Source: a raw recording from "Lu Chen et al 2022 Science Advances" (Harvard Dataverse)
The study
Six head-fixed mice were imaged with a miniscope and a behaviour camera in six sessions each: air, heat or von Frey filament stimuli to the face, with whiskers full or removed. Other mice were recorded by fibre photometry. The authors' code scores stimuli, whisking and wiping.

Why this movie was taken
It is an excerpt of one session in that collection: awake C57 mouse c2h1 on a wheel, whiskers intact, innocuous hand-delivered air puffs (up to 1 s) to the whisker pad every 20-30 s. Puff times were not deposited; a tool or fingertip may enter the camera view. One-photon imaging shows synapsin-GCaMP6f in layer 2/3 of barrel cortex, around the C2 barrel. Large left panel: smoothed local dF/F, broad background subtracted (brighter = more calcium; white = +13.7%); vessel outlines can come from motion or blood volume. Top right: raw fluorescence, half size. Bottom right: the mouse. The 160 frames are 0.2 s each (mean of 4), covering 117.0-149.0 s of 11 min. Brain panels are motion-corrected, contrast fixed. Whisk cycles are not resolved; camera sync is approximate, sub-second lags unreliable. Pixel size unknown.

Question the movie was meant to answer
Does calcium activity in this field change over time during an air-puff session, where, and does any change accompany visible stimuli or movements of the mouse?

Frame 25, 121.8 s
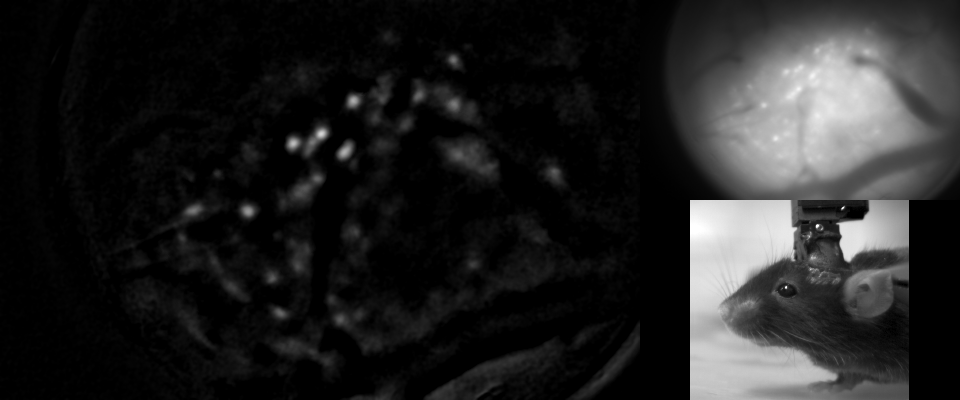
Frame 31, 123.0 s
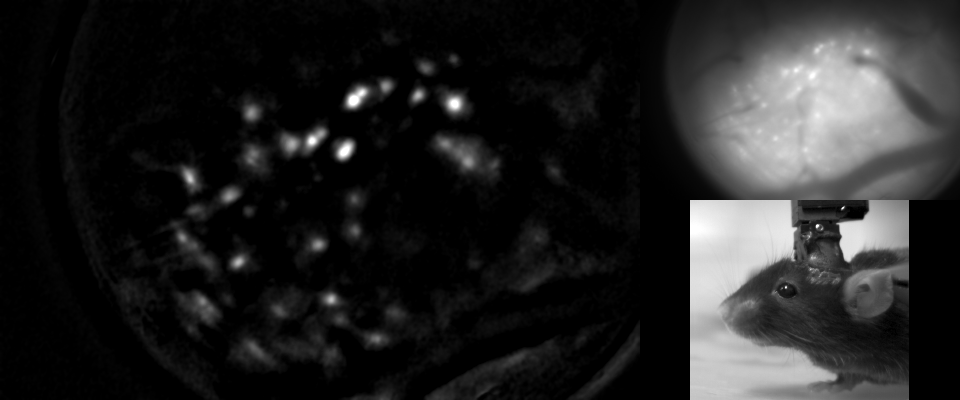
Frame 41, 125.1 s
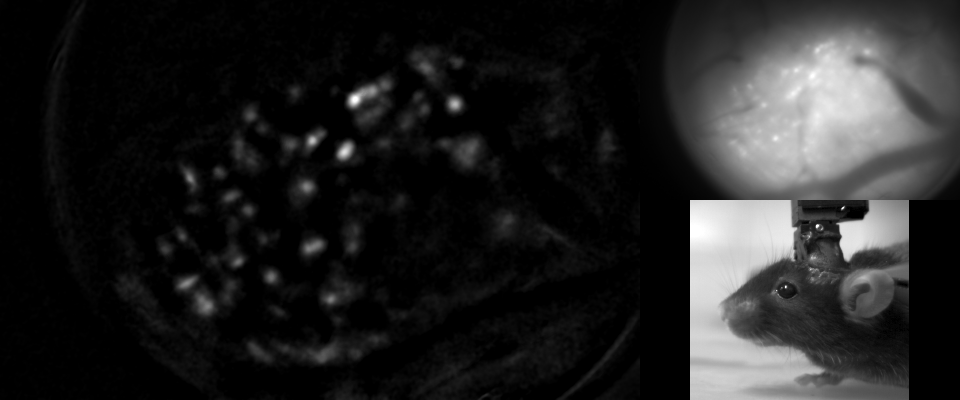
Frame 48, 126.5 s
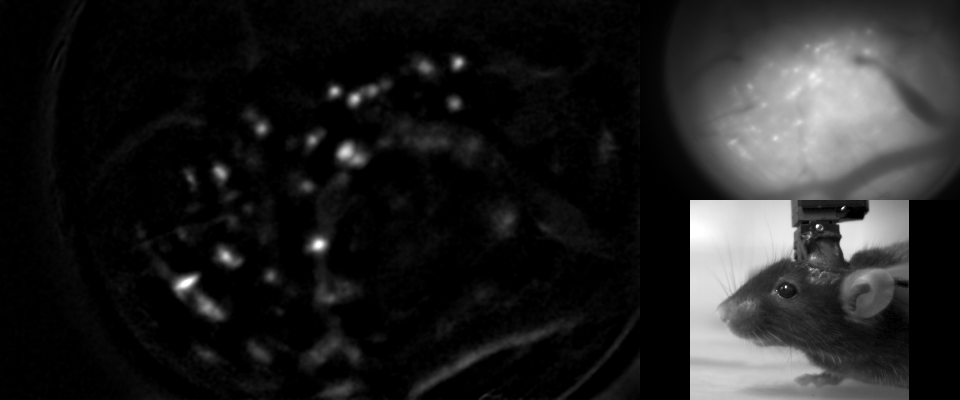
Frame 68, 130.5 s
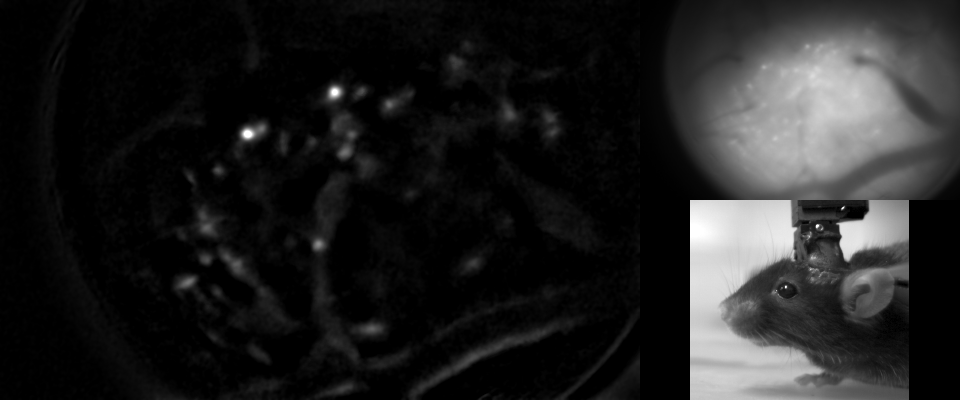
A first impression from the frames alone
Solid dark vessel contrast appears after both tool approaches but not after the tool-free bouts. Seen: the central vessel becomes a wide, sharp dark channel at 121.4-122.4 s and at 142.2-144.4 s. In the three bouts without a tool (about 124, 133 and 138 s) its positive outline only disappears or leaves a faint trace. The notes measured raw brightening of about 7-10% around tool approaches and about 3-6% at several other bout onsets. Inference: the clearest stimulus-related signal here may be a broad neuropil or haemodynamic response, which the local dF/F removes, rather than selective single-cell firing. An onset within about a second suits either tissue brightening around an absorbing vessel or functional hyperaemia. Greater arousal or brain displacement with the tool could do the same.

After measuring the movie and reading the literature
Cortical vessel darkens with movement, most after puffs
A surface blood vessel in the mouse's whisker cortex darkens and looks wider about a second after each bout of movement in this clip, and most after the experimenter's tool comes near the face, which fits ordinary activity-driven widening of a small artery but was not tested with a blood-sensitive channel.

Two limits first. No blood-sensitive channel exists here, so the cause is inferred. And the claim that the tool adds to movement could be tested in only two of six movies.

The first reader saw the central vessel become a solid dark channel after both tool approaches but not after three tool-free bouts. In raw fluorescence, all five bouts darken it. Lumen darkness relative to neighbouring tissue is about 5% at rest, 7.6-8.3% at the three tool-free peaks and 9.1-10.2% after the two tool approaches; it had already risen before the first tool appeared. The display made a graded change look all-or-none, by clipping at each pixel's 30th percentile. The raw panel has no background subtraction, so projection did not create the change; averaging four frames blurs timing, and a 32-s excerpt leaves two tool events. In the far vessels the lumen centre is flat, but their edges darken after the tool by 0.4-3.7 points, and background subtraction imitates much of their dark look.

Brighter tissue around a passive absorber is disfavoured: near 124 s tissue and lumen both gain about 9% while the vessel is relatively pale. Rigid shifts are tiny. Darkness and apparent width rise together about one second after movement, and filtered movement explains 70% of the variance. A pial arteriole dilating is the best reading, matching the 1.3-2 s peak known for awake mice.

All twelve tool approaches in six movies from four mice exceed the values outside the event windows, sometimes barely (23.85 against 23.69 in c2h6), and hands are in view at some outside maxima. The shift test (pooled p<5e-5) is indicative only. Moved copies of each vessel line match the score in 0-3% of cases. Where a movement model works, four of four post-tool windows exceed it by 0.9-1.7 points; elsewhere it fits poorly, and one c2h4 event shows no excess. Movement correlation is also weak in some movies (0.11-0.58). Touch, startle, whisking and arousal remain unseparated.

So a vessel-related signal is real, strongest after the tool, and not exclusive to it. Whether it or neuropil outweighs single-cell firing is untested. The phenomenon and its optics are established, and movement is a known confound. The source paper was not found. The practical point is a caution: blood can contaminate movement- and puff-locked fluorescence here.

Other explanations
1. Tissue or neuropil brightening around a passive absorber, about 12% as main cause of the central change. For: raw brightness correlates with depth (r=0.8), and the display darkening of the far vessels is largely imitated by this arithmetic. Against: at 123.6-124.6 s tissue is +8.8%, lumen +9.3%, yet depth is low (6.3%); with filtered motion included, tissue adds nothing (R2 0.705 both ways); in c2h6 the vessel darkens while the field dims. Bright cells beside the vessel are not the cause in the main movie, since either bank alone and the median agree; in c2h1 trimmed a cell lies beside the vessel and agreement is weaker (r 0.80-0.94).

2. Displacement or defocus, about 7%. For: tool visits bring vigorous movement, and the edges of the lower-right vessel change. Against: residual rigid shifts are at most 0.2 px, depth lags motion by about 1 s, and sham lines rarely behave alike. Axial movement and non-rigid deformation were not measured.

3. Movement or arousal alone, no sensory part, about 45% as the whole of the tool excess. For: all tool-free bouts darken the vessel; the second tool bout is the longest; one c2h4 event shows no excess. Against: 4 of 4 windows exceed prediction in the two testable movies. Whisking, startle and pupil were not measured.

4. Slow vasomotion coinciding by chance, under 3%: 12 of 12 approaches show the rise.

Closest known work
Nearest: PMC7481125 (opened passages). Awake mice, 0.3-s whisker stimulus, pial artery dilation peaking at 1.3-2 s, mean +7.5%. Same latency range and response; differs by OCT angiography and 530 nm reflectance with a controlled stimulus. What is left as new is only that lumen contrast in archived one-photon miniscope GCaMP data shows a comparable event.

Others, all opened at selected passages: PMC12119086, GFP imaging: vessel area and lumen fluorescence track occlusion; V1/ACC, activity-independent label. PMC7556878, locomotion dilates somatosensory arterioles, blocked by local silencing; no puff. PMC11931294, locomotion-evoked haemoglobin changes in barrel arteries and veins, scaling with event size; optical spectroscopy. It also reports vein responses, relevant to the edge changes seen here. PMC8802326, body motion drives haemodynamic signals comparable to sensory ones. PMC5003860, GCaMP-blood cross-talk; darker vessels in 530 nm ratio images mean dilation.

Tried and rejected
Tool-only trigger: rejected, 3 of 3 tool-free bouts darken the vessel and it darkens before the first tool. Tissue brightening as main cause: disfavoured by the 124 s frames and regression. Rigid registration shifts: too small. Generic contrast change anywhere in the field: sham lines score as high in only 0-3%. 'Large vessels do not respond': narrowed; their lumen centres are flat but their edges darken by 0.4-3.7 points after tools. A first z-scored pass gave high tool scores for them (0.98, 1.34), which led to that check. Tool beyond movement in all movies: not testable in 4 of 6. The right-hand vessel in c2h2 no-whisker does not follow motion. Calcium versus blood in the global brightening: cannot be separated; photometry mice were not available.

